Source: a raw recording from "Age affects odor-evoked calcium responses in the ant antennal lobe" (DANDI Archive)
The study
The authors image odour-evoked calcium signals in the antennal lobe of living clonal raider ants (Ooceraea biroi), about two weeks or two months old, to ask whether odour coding differs with age. Ants receive five general odorants, two alarm pheromones or paraffin oil solvent; odours are at 3% or 48%.

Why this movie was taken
It is one recording of many, not chosen for what it shows. A 16-day-old line B worker (ie1-DsRed, ObirOrco-QF2, 15xQUAS-GCaMP6s) is given 48% 4-methyl-3-heptanol, an alarm pheromone, triggered from 2.4 to 7.4 s. GCaMP6s reports calcium in Orco-positive olfactory sensory axons in the glomeruli. Right lobe; up is lateral, right anterior, though the picture may be rotated or mirrored. Top row: mean of 4 planes 25-70 µm deep; bottom: 4 planes 85-130 µm deep. Left: fluorescence. Right: dF/F against the first 3 volumes (dark grey no change, brighter a rise, black a fall). 40 two-photon volumes, 1.21 s apart, 0 to 47.18 s; pixels 0.385 µm. Only 8 of 33 planes are used, so some glomeruli are missed. Planes are aligned in x and y only; depth shifts can cause flicker or mottling, and bleaching slow dimming.

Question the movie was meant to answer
Does calcium in the glomeruli of this young ant change around the odour pulse, and if so where, when and for how long?

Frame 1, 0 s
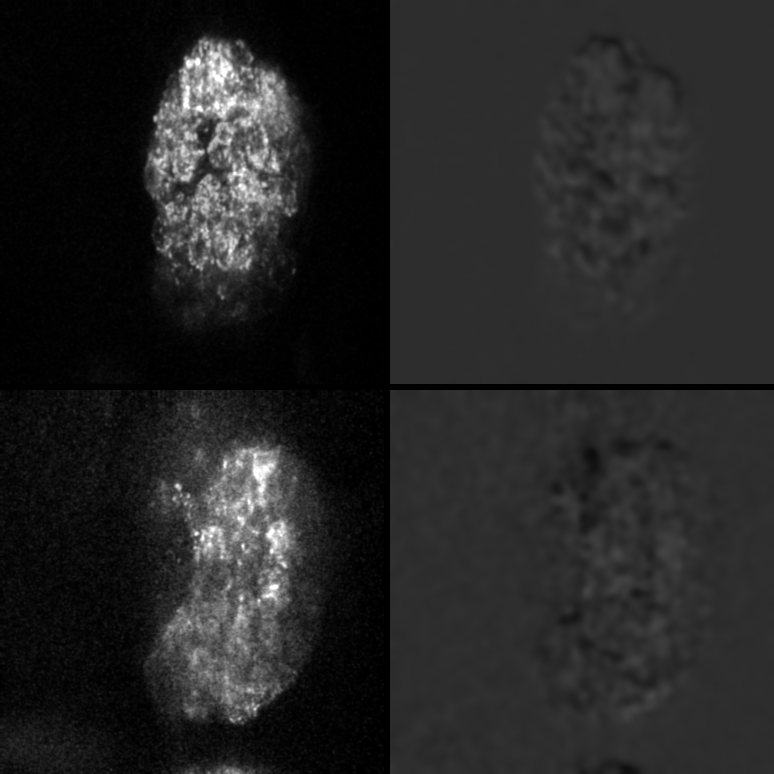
The axon terminals of olfactory sensory neurons are at rest in this antennal lobe, before the alarm pheromone arrives. Each neuron has its cell body in the antenna and typically expresses one odorant receptor, which works with the co-receptor Orco as an odour-gated cation channel. Axons sharing a receptor generally converge on one glomerulus, where they contact projection neurons and local interneurons, both unlabelled here. Spikes reaching the terminals open calcium channels, so GCaMP6s reports the sensory input to each glomerulus rather than the lobe's output.

In the shallow planes, the labelled axons pack into many small, closely fitted glomeruli, outlined by bright rims and separated by dark clefts that probably hold unlabelled cells or neurites. The deeper planes show bright clusters in one half and a more even, dimmer neuropil in the other. This resting brightness mixes reporter expression, axon density and baseline calcium, so bright glomeruli need not be active ones.

The dF/F maps show only weak mottling and no glomerulus-shaped rise. This volume is part of its own baseline, so near-zero change is expected. The pulse will test whether 4-methyl-3-heptanol, at a high dose, recruits a few glomeruli or many; in earlier work on this species, alarm pheromones activated small sets.

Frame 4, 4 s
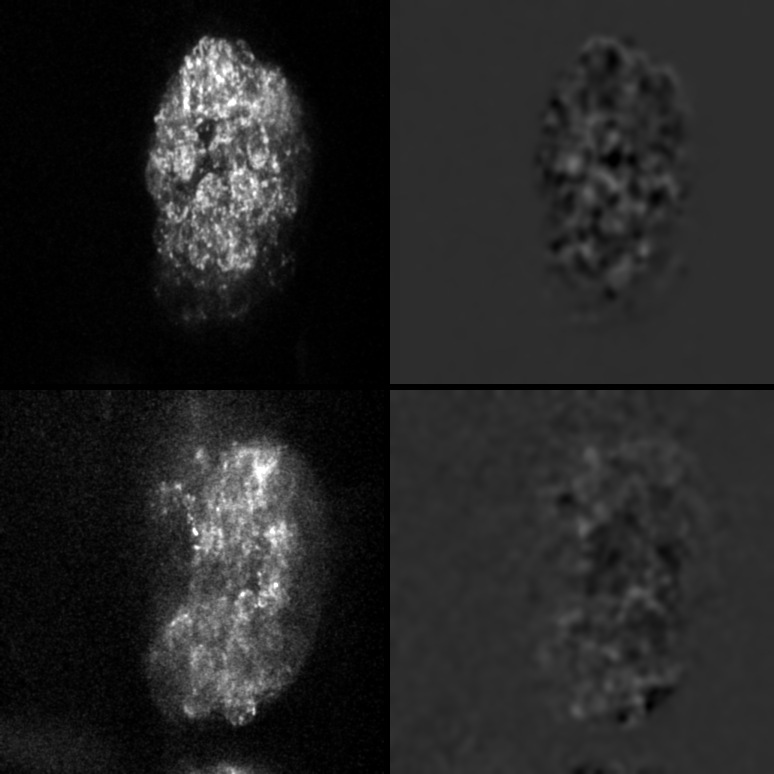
No glomerulus shows a convincing calcium response yet, about 1.2 s after the pheromone was triggered. The sensory axon terminals show only interleaved small rises and falls in dF/F across the whole shallow lobe, without a discrete set of glomeruli brightening. This mottling had begun by 1 s, before the trigger, and strengthened gradually. Over the same interval several shallow glomeruli changed from bright rims to more filled profiles, so the lobe has probably shifted slightly in depth, perhaps moved by muscles or haemolymph flow. The deeper lobe has faint rises near dark patches, including a sharp loss at one margin, which also fits tissue displacement better than receptor input.

A true response could still be on its way: odour must reach the antenna, open receptor–Orco channels and drive spikes to the terminals. Most of that neural chain takes well under a second, so delivery delay is the likelier lag. Responding glomeruli may also lie outside the sampled planes, or be hidden by the movement.

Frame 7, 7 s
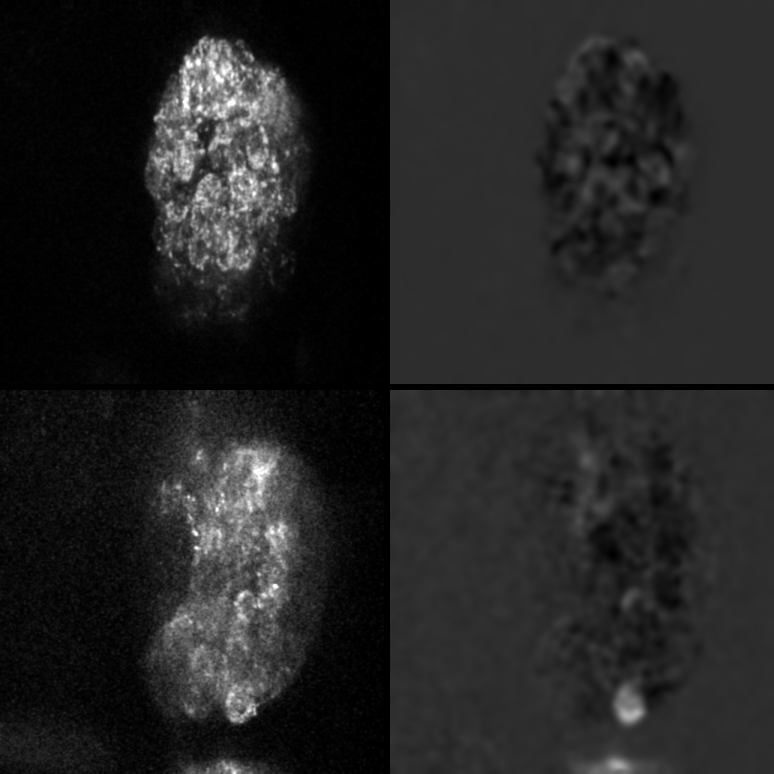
Sensory axons in one deep glomerulus are now responding, probably to the alarm pheromone. Calcium rises faintly at about 6 s and strongly by 7 s, filling a compact, rounded profile at the lobe's margin, probably the medial one. The same glomerulus stands out in the fluorescence, and its gain far exceeds the mottling, so receptor-driven spiking explains it better than the tissue shift. Onset about 3.6 s after the trigger supports slow odour delivery.

A second patch brightens in step across the dark gap, at the edge of the field. It could be a matching glomerulus in the opposite lobe, but too little is visible to tell.

Shallow glomeruli keep their earlier mottling, and most of the deep lobe dims slightly, through bleaching or depth shift more likely than inhibition. Even at 48%, the input is thus sparse so far, as in earlier work, where a few glomeruli carried the alarm signal.

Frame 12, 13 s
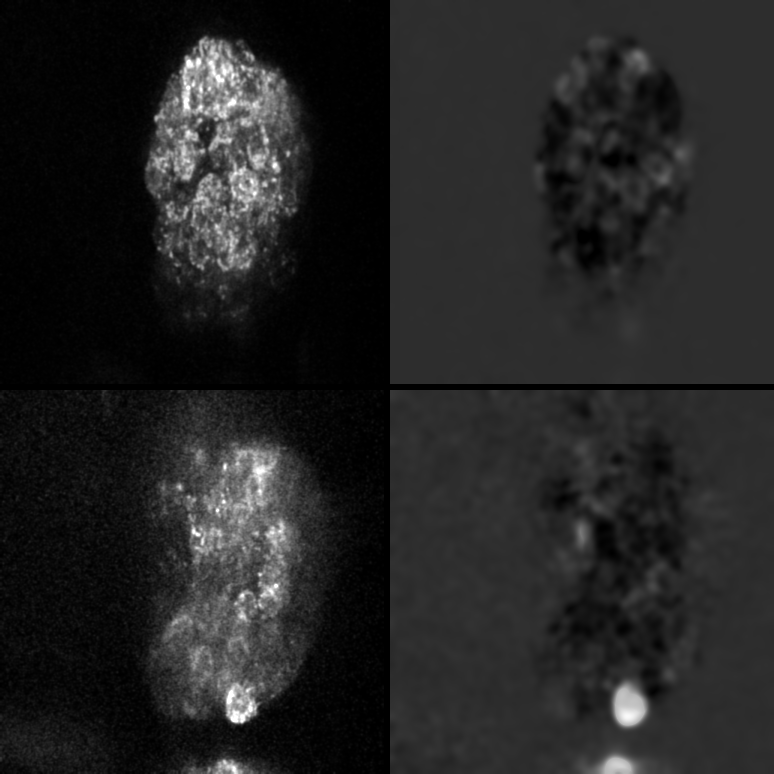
The sensory axons of the responding glomerulus drive its calcium higher, to a peak of about 120% above baseline at 12 s, and hold it there. dF/F climbs steeply from about 40% at 7 s to nearly 100% at 10 s, and is still close to the peak at 13 s, 5.6 s after the trigger ended. The late onset implies a late odour offset, and GCaMP6s decays over a second or more, but these probably do not cover the whole plateau. Pheromone lingering at the antenna, continued receptor firing or residual terminal calcium could sustain it; the compressed dF/F scale and some saturation flatten the peak.

The patch across the dark gap rises in parallel and also peaks near 12 s, strengthening the case for a matching glomerulus in the opposite lobe. A faint shallow glow directly above the deep glomerulus is probably its upper edge or blurred light.

Input also spreads slightly in the shallow planes. A dim glomerulus at the lateral margin gains about 40% by 10 s while keeping its position and outline, so a weak receptor-driven response is likelier than displacement. Two or three other marginal patches rise by 25 to 40% but are less certain, because the lobe is moving and one had begun before the pulse. A small streak at the deep lobe's margin appears by 10 s, but it borders dark patches and its bright points shift, so displacement remains likelier there.

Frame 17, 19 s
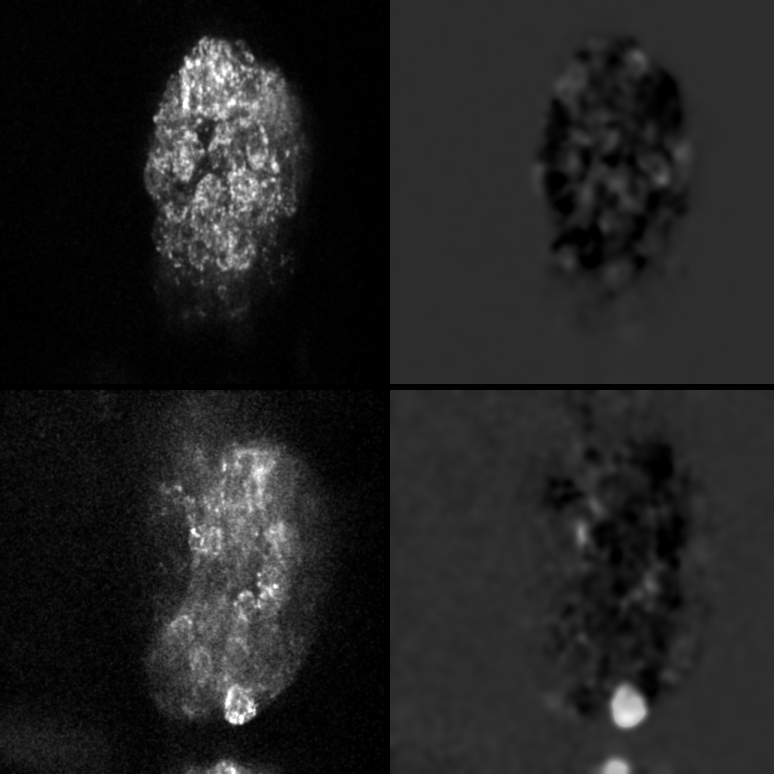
The responding glomerulus still receives strong sensory input, or at least keeps its terminal calcium high, about 12 s after the trigger ended. Its dF/F eases only from about 118% at 13 s to 110% at 19 s, no more than the dimming of the neuropil around it. A late odour offset plus GCaMP6s kinetics now looks inadequate to explain this; lingering pheromone or receptor neurons that keep firing is more probable. In fly receptor neurons, terminal calcium stays high during long odour stimuli although firing at the antenna adapts (PMC6581506), so the terminals alone cannot show how strongly the neurons fire.

The patch across the gap behaves differently, falling from about 126% to 76% above baseline. The opposite glomerulus may be quietening sooner, but only its cut edge is in view, so a small tissue shift could remove much of this signal. The faint shallow glow above the main glomerulus fades as well, and the weak rise in the shallow lateral glomerulus begins to ease.

Dark patches deepen through both depths without following glomerular borders, so drift and bleaching fit better than presynaptic inhibition, though some inhibition could be hidden. The marginal streak persists without growing, and no strong new glomerulus joins.

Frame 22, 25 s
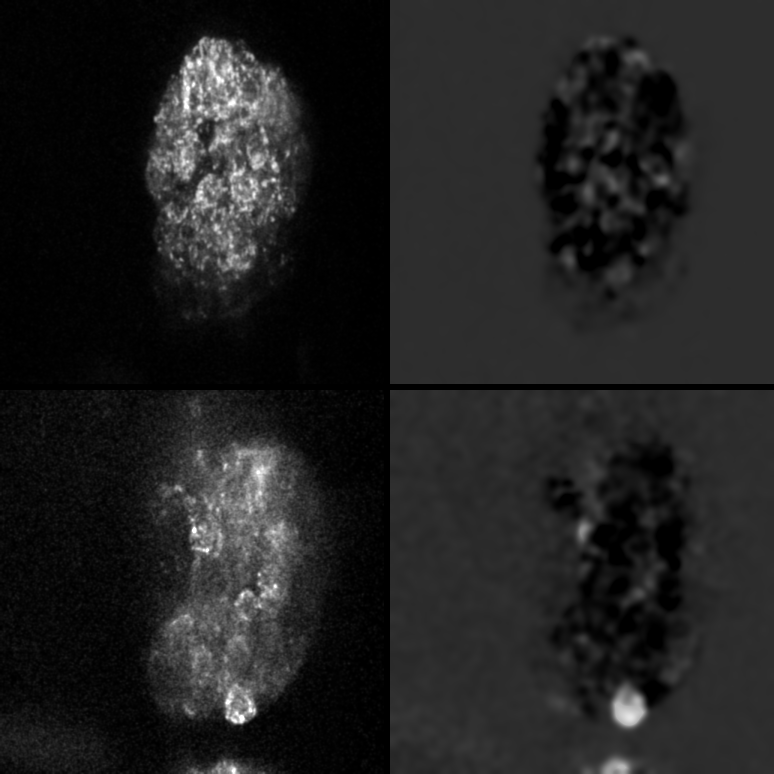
The responding glomerulus begins to lose terminal calcium, although it remains well above baseline about 18 s after the trigger ended. Its dF/F falls from about 110% at 19 s to 84% at 25 s, with the loss starting soon after 19 s and visible last along its upper edge. The neuropil around it dims by only a few per cent over these seconds, so bleaching explains part of the fall but probably not all. This would fit sensory firing easing as pheromone clears or receptors adapt, with calcium pumps then emptying the terminals.

The patch across the gap changes less, from about 76% to 65%, after its earlier steep drop. The weak shallow lateral glomerulus declines too, to about 16% above baseline. A depth shift near 24 s complicates all of these: a bright deep cluster at the opposite end of the lobe takes on a ringed outline and shallow glomeruli change texture abruptly.

The dark patches deepen and merge through both depths, most clearly from 23 s. Bleaching plus movement remains likelier than inhibition of receptor terminals, because the loss still ignores glomerular borders. The marginal streak is little changed, and no further glomerulus is recruited.

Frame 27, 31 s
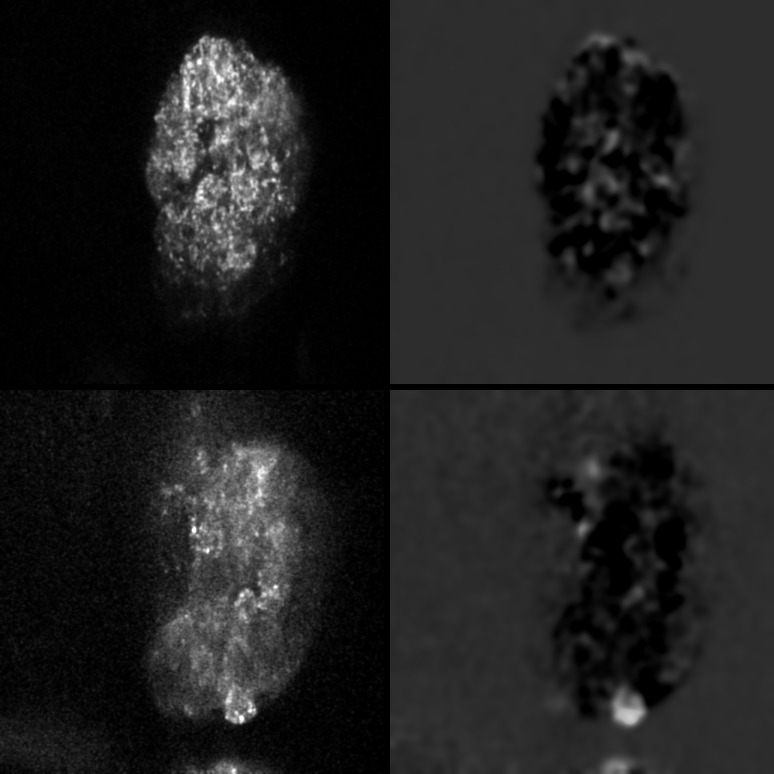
The sensory axons of the responding glomerulus keep losing terminal calcium, about 24 s after the trigger ended. Its dF/F slips from about 84% at 25 s to 51% at 31 s, with a growing notch along its upper edge, while its lower part is still about 85% above baseline. The patch across the gap falls by a similar proportion, from about 65% to 40%, which strengthens the reading of a shared decline. A fall this slow suggests that receptor firing is tapering, as pheromone leaves the antenna or the neurons adapt, rather than stopping abruptly; GCaMP6s decay alone should be faster. Bleaching and drift add to the loss, since the dark patches also deepen in both depths and the deep clusters keep changing outline.

A faint glow returns from about 27 s near the opposite end of the deep lobe, beside a dark patch. It was also present at 2 s, before the pulse, so displaced axons are likelier than a late response. The marginal streak loses about half its gain; its course loosely follows the odour response, but its bright points move, so displacement remains likelier. The weak rise in the shallow lateral glomerulus has almost gone.

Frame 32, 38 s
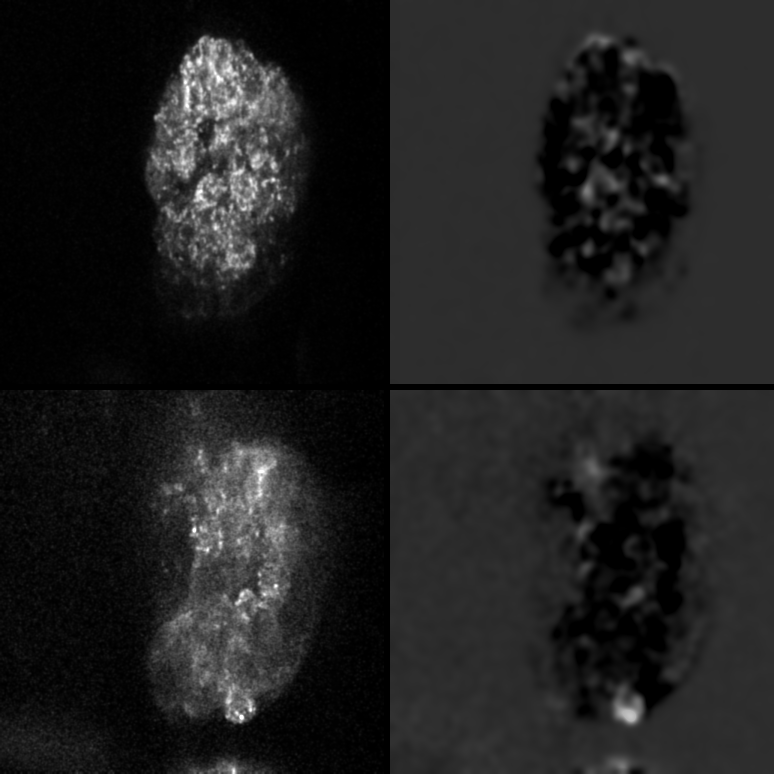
The responding glomerulus keeps losing terminal calcium, about 30 s after the trigger ended, but its lower part is still about 55% above baseline. The dF/F of the whole glomerulus stays near 47% until 35 s and then falls to about 34% by 38 s, when the upper notch has widened and the bright area has shrunk. The patch across the gap dims further too, to about 24%, so receptor firing is probably still tapering on both sides, if this is the matching glomerulus.

The uneven loss needs caution. Axons sharing one receptor would be expected to quieten together, yet the upper part has almost reached baseline first and the fluorescence looks ringed. The surrounding neuropil is now about a fifth dimmer than at the start, so bleaching and a depth shift are probably exaggerating the decline, and the deep bright cluster nearby also changes outline at 38 s.

The marginal streak weakens, while the glow at the lobe's opposite end persists but stays diffuse. A small mid-lobe streak beside the shifting cluster also persists without a sustained rise, so nothing suggests late recruitment.

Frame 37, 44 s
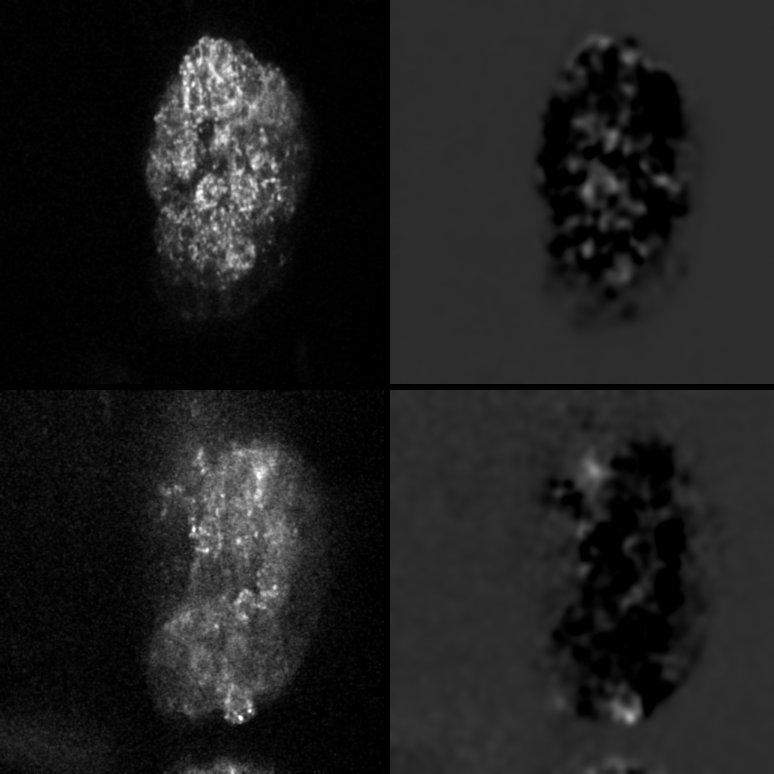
The responding glomerulus has lost most of its calcium rise by 44 s, about 36 s after the trigger ended, though part of it remains above baseline. Its dF/F falls from about 34% at 38 s to 12%, and the compact profile breaks into a dim, uneven smear along the lobe's margin. The patch across the gap shrinks to a faint trace over the same interval. This shared fall still fits sensory firing tapering as pheromone clears or receptors adapt. However, the surrounding neuropil is more than 20% below its own starting level, so bleaching and depth shift hide some of the remaining calcium: measured against its neighbours, the glomerulus is still clearly brighter than at rest. The true return to rest cannot be timed exactly.

The glow at the opposite end of the deep lobe becomes brighter and more compact, rising while the odour response falls. It sits beside deepening dark patches and was seen before the pulse, so it more likely reflects labelled axons drifting into the plane than late recruitment, although spontaneous activity is possible. Shallow glomeruli show no new response.

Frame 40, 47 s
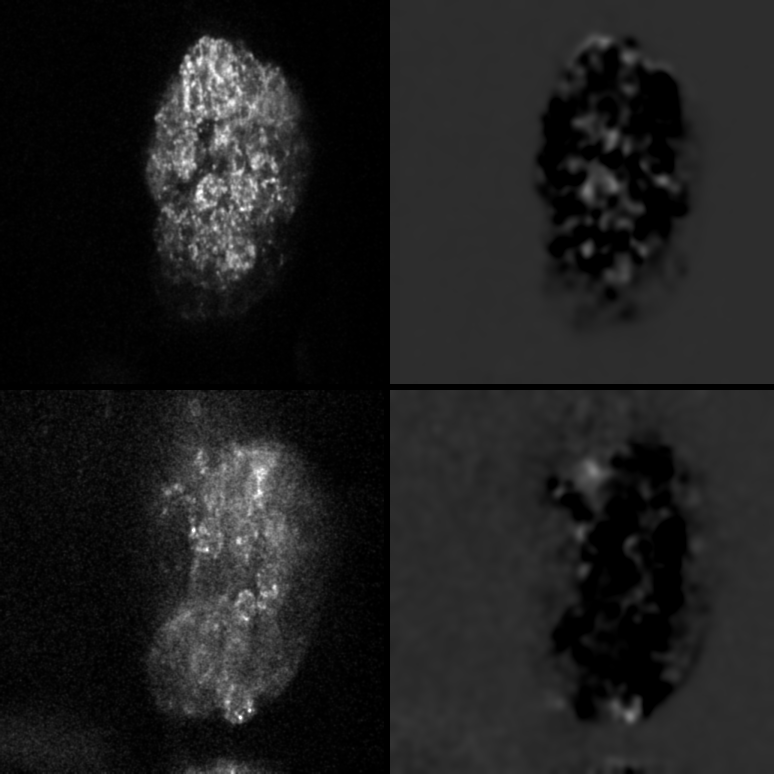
The responding glomerulus ends the recording, about 40 s after the trigger ended, near its starting brightness but probably not fully at rest. Its dF/F slips from 12% at 44 s to about zero at 47 s, with small fragments still above baseline, and the patch across the gap also reaches about baseline. The surrounding neuropil has lost about a quarter of its light, so a glomerulus back at its starting brightness may still hold raised calcium. It remains a distinct ringed profile, brighter than its neighbours than it was before the pulse. Sensory input on both sides is therefore much weaker, but it cannot be said to have stopped.

The glow at the lobe's opposite end stops growing and holds within flicker, without taking on a glomerular outline, so displaced axons remain likelier than late recruitment.

In this ant, then, the sampled input to 4-methyl-3-heptanol is sparse but long: one strong deep glomerulus, rising from about 6 s, peaking near 12 s, easing from about 20 s and falling below half its peak by about 31 s, with a weaker shallow glomerulus at the lateral margin probably joining it. One trial without a solvent comparison cannot prove odour specificity or show an effect of age.

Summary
Olfactory sensory neurons carry odour information from the antenna to the lobe, where axons sharing a receptor generally converge on one glomerulus. Odour opens receptor–Orco channels, spikes reach the terminals, and GCaMP6s reports the calcium that enters there. At 0 s the terminals were at rest, and by 4 s they showed only mottling that fits tissue movement. One deep glomerulus at the probably medial margin then responded, rising faintly at about 6 s and strongly by 7 s, to about 120% above baseline at 12 s. It held near that level until about 19 s, then declined steadily, falling below half its peak by about 31 s and reaching its starting brightness by 47 s. A patch across the midline gap rose with it and dropped sooner. A dim shallow glomerulus at the lateral margin probably joined, gaining about 40% by 10 s and fading by about 31 s. Lingering pheromone or prolonged receptor firing probably sustained the signal, while bleaching and depth shift darkened both depths by 20% or more and distorted the decline.

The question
The movie answers this partly. Calcium clearly rises in one deep glomerulus: it is at baseline at 0 s, compact and bright at 7 s, strongest at 12 s, shrunken at 38 s and fragmentary at 47 s. The response starts about 3.6 s after the trigger and lasts at least 35 s. Where and when it starts are clear; its true end is not, because bleaching and movement lower the baseline, and against its neighbours the glomerulus is still brighter at 47 s than before the pulse. The sparseness is that of this trial: in another recording from the same ant with the same odour and dose, the same glomerulus responded most strongly but much of the deep lobe rose too, whereas with 4-methyl-3-heptanone it did not rise. Weak responses, inhibition and glomeruli in unused planes could be missed. A single trial without solvent cannot establish odour specificity, and one ant says nothing about age.

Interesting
1. Terminal calcium stays near its peak for about 12 s after the trigger ends and above half of it for over 20 s. Receptor neurons may keep firing, or pheromone may linger in the airstream or on the antenna. In flies, terminal calcium stays sustained during long stimuli although firing adapts (PMC6581506), so it may overstate firing. I am confident of the persistence, not its cause. Measuring the pulse with a photoionisation detector while recording antennal sensilla would separate these.

2. The patch across the gap starts with the main glomerulus but loses its signal sooner, so the matching glomerulus of the opposite lobe may receive the same input. This is moderately likely, but the patch is cut off by the field. Imaging both lobes, then removing one antenna, would test whether each side depends on its own antenna.

3. The responding glomerulus has a bright rim in fluorescence from about 7 s, as do many shallow glomeruli at rest. Sensory terminals may concentrate in an outer shell, as honeybee receptor axons do (PMC4148592), leaving the core to other neurites. I am fairly unsure, since depth shifts change these outlines. Orco and synaptic staining at high resolution would test it.

